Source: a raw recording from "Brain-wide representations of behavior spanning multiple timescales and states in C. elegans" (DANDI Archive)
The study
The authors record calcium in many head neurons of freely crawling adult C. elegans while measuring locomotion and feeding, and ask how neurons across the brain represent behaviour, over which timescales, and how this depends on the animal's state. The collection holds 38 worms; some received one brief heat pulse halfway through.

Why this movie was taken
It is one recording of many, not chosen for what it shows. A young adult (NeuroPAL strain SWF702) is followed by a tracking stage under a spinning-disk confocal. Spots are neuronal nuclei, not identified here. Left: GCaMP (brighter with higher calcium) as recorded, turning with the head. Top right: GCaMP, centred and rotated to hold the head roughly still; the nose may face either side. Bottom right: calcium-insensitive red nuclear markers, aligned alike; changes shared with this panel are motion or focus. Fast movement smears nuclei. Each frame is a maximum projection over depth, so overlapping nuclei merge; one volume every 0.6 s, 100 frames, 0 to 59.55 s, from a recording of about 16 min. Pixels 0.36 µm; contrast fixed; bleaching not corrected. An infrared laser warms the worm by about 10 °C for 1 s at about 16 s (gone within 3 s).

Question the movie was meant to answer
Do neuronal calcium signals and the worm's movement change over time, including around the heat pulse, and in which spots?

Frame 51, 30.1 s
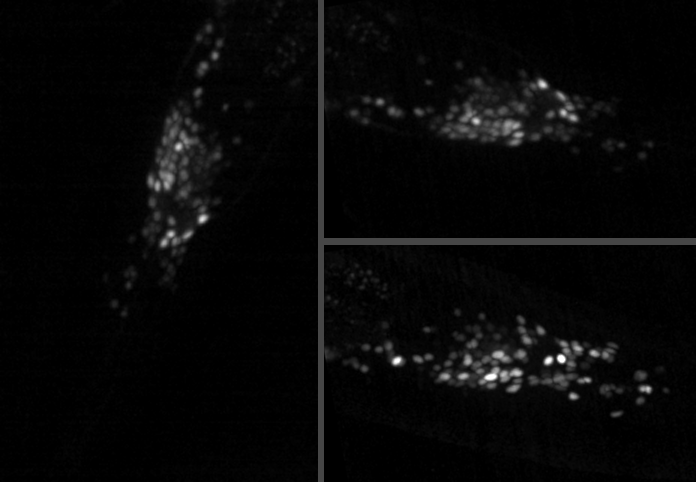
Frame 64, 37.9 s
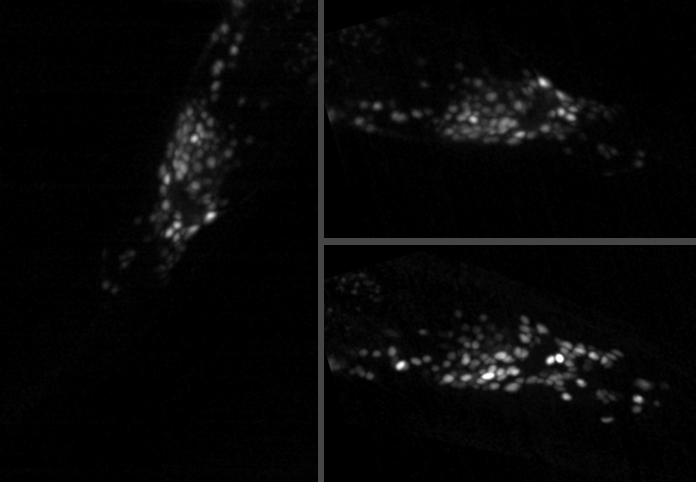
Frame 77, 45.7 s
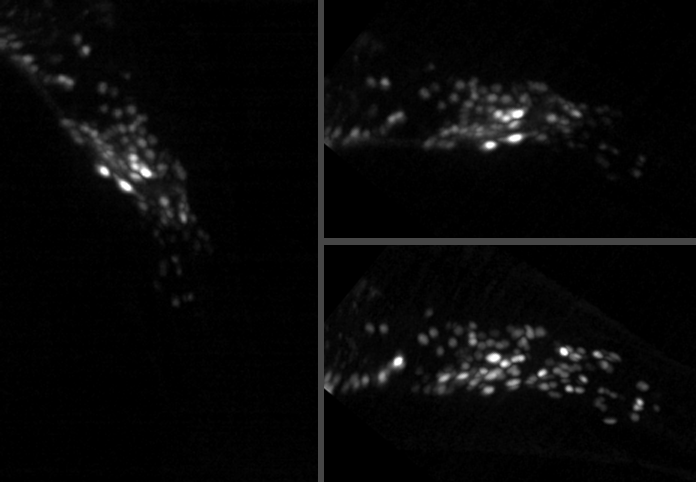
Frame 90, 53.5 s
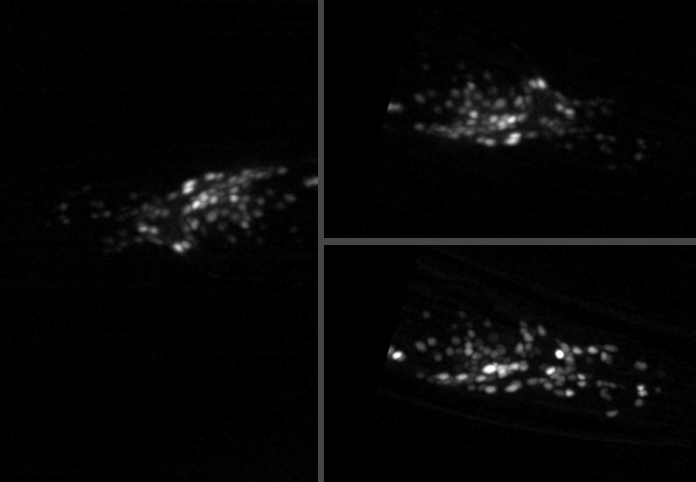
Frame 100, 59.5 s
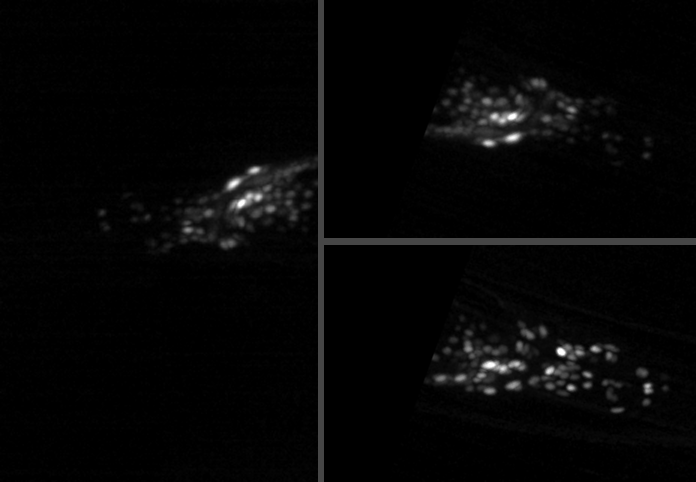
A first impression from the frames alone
The two opposing populations switch in a fixed cyclic order: both low on entering a reversal, both high on leaving it. Seen: entering the 40.9 s reversal, the dorsal nucleus is already dim at 42.1 s while the ventral pair and cluster are only partly up; they are intense by 43.9-45.7 s. Leaving it, the dorsal nucleus is visible again at 50.5-52.3 s while the ventral pair and cluster are still strong, and they fade only by 53.5-55.9 s. The 57.1-59.5 s entry repeats the dorsal-first order. Established: GCaMP rises faster than it decays, which alone would make the two signals overlap at every switch. Inference: the low-low gap on entry is not explained by sensor decay, so the system may pass through distinct transition states (dorsal shut-off, then ventral recruitment; dorsal recruitment during the turn, then ventral release) and not act as a symmetric flip-flop. Roll and the display ceiling are real confounds.

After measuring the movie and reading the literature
Forward and reverse neurons switch along different paths
In one reversal of one worm a forward-active nucleus went dark quickly at the start and came back while reversal-active nuclei were still bright at the end, but the proposed fixed order held by more than one imaging step in only 4 of 8 reversal starts and 5 of 10 reversal ends scored across worms.

The fixed order fails its count. The first reader proposed that forward-active and reversal-active neurons always trade places dorsal-first, both low on entering a reversal and both high on leaving. Across scored non-heat events, the dorsal signal led by more than one volume at 4 of 8 entries and 5 of 10 exits; most others were ties and one of each ran the other way. The decisive test, unclipped identified traces over the full recording, could not be run.

What is seen is narrower. In this worm a dorsal nucleus is bright in forward movement, and ventral nuclei and a deeper cluster are bright in reversals. I followed one dorsal and one ventral nucleus on their red markers. Entering the 40.9 s reversal, dorsal falls from 768 to 253 in 2.4 s while ventral rises from 265 to 817, crossing at 0.29 of range. After the 48.1 s end, dorsal climbs over several seconds while ventral is still bright, crossing at 0.71. At ventral 850, dorsal is 249 entering and 761 leaving; red normalisation keeps this (0.51 against 1.53). That is one entry and one exit. The 57.8 s entry crosses at 0.44-0.49, and at 40.9 s both signals start to change within one or two volumes, so a separate shut-off stage is not resolved.

Could the display have made it? Partly. Depth projection swaps in another ventral nucleus before frame 70, the exit ventral spot is two-lobed, the head rolls at the switch, and ventral values are clipped. Red changes only 25-30%, so these do not explain the dorsal change. A symmetric switch through a slow sensor would overlap at both ends, which the entry does not; but with an assumed 2.5 s decay the red-normalised exit overlap disappears (0.41).

None of five other worms gave a clean, full repeat: one weak, one with clear entries but an ambiguous exit, one without a loop (0.54 against 0.54 and 0.55), two unusable. Pooled with the main movie, 6 of 7 chosen entries cross below 0.5 and 9 of 9 chosen exits at or above it (p=0.0017), but events are not independent and windows were picked by reversal correlation.

The likeliest cause, untested, is that each cell has its own speed. Nearest known work already shows directed loops with different reversal-onset and turn phases (PMC6624016), and RID's slow rise after reversals (PMC5120884). RID is only a candidate for the dorsal nucleus. The source paper could not be opened. What remains is one two-cell illustration of known dynamics.

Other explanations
1) A fixed cycle of distinct network states (the reader's view), about 0.08. For: open loop at one tracked entry and exit; lower crossings at entries than exits when pooled. Against: D-first by more than a volume in only 4 of 8 entries and 5 of 10 exits; simultaneous onsets at 40.9 s; mid-level crossing at 57.8 s; no loop in other5.
2) GCaMP decay alone, about 0.07. For: could produce the exit overlap, and the red-normalised exit drops to 0.41 at a 2.5 s decay. Against: predicts overlap at entry too; D falls in about 0.5 s.
3) Projection, roll, neighbour mixing and clipping as the main cause, about 0.15. For: the head rolls at frames 69-72, red changes 25-30%, the maximum projection swaps nuclei when V is dim, the exit V spot is two-lobed, V is clipped. Against: green changes far exceed red, and the D difference at equal V remains with red normalisation; D is isolated in red.
4) Window, normalisation and event choice, about 0.05 for the main movie but a serious weakness for the pooled result.

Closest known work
Nearest: PMC6624016 (passages opened): neural activity of immobilised worms, re-analysed from Kato et al. 2015, forms directed loops with separate RISE (reversal onset) and FALL (turn) phases, so entry and exit already take different paths. Differs: immobilised, population level.
PMC5120884 (passages opened): RID is low in reversals, rises in forward movement with about 10 s lag to its peak, and falls on reversal. Same: slow return of a forward-active cell. Differs: identified single cell, no opposing cell.
PMC13246447 and preprint PMC11326294 (passages opened): stereotyped neural sequences at reorientations in freely moving NeuroPAL worms; no two-cell crossing-level comparison in the passages read.
PMC7338056 (passages opened): AIB ramps in reversals; forward, reversal and turning modules with feedforward excitation and mutual inhibition.
PMC12768384 (passages opened): model of anticorrelated forward and reversal clusters.
PMC8570696 (abstract only): RIM stabilises forward and reversal states.
Left as new: only a comparison of two unidentified nuclei at equal ventral level during one reversal of a freely crawling worm.

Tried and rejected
Box-maximum traces for V's floor: rejected, because another nucleus is brightest before frame 70. Automatic red-peak tracker: lost D after frame 82, V near frames 92-97, and C and V2 widely; bad stretches were replaced by hand anchors, and C values near frames 70-73 remain uncertain. Heat-linked entries near 16-17 s excluded: frame 29 is smeared and dim and V was already high in the main movie; their apparent low crossings (0.16-0.21 in other2, other3, other5) were not counted as support. other6 was dropped and other3 is unreliable. Red-normalised, nucleus-tracked traces in other movies and tests on the full 16 min were not made.

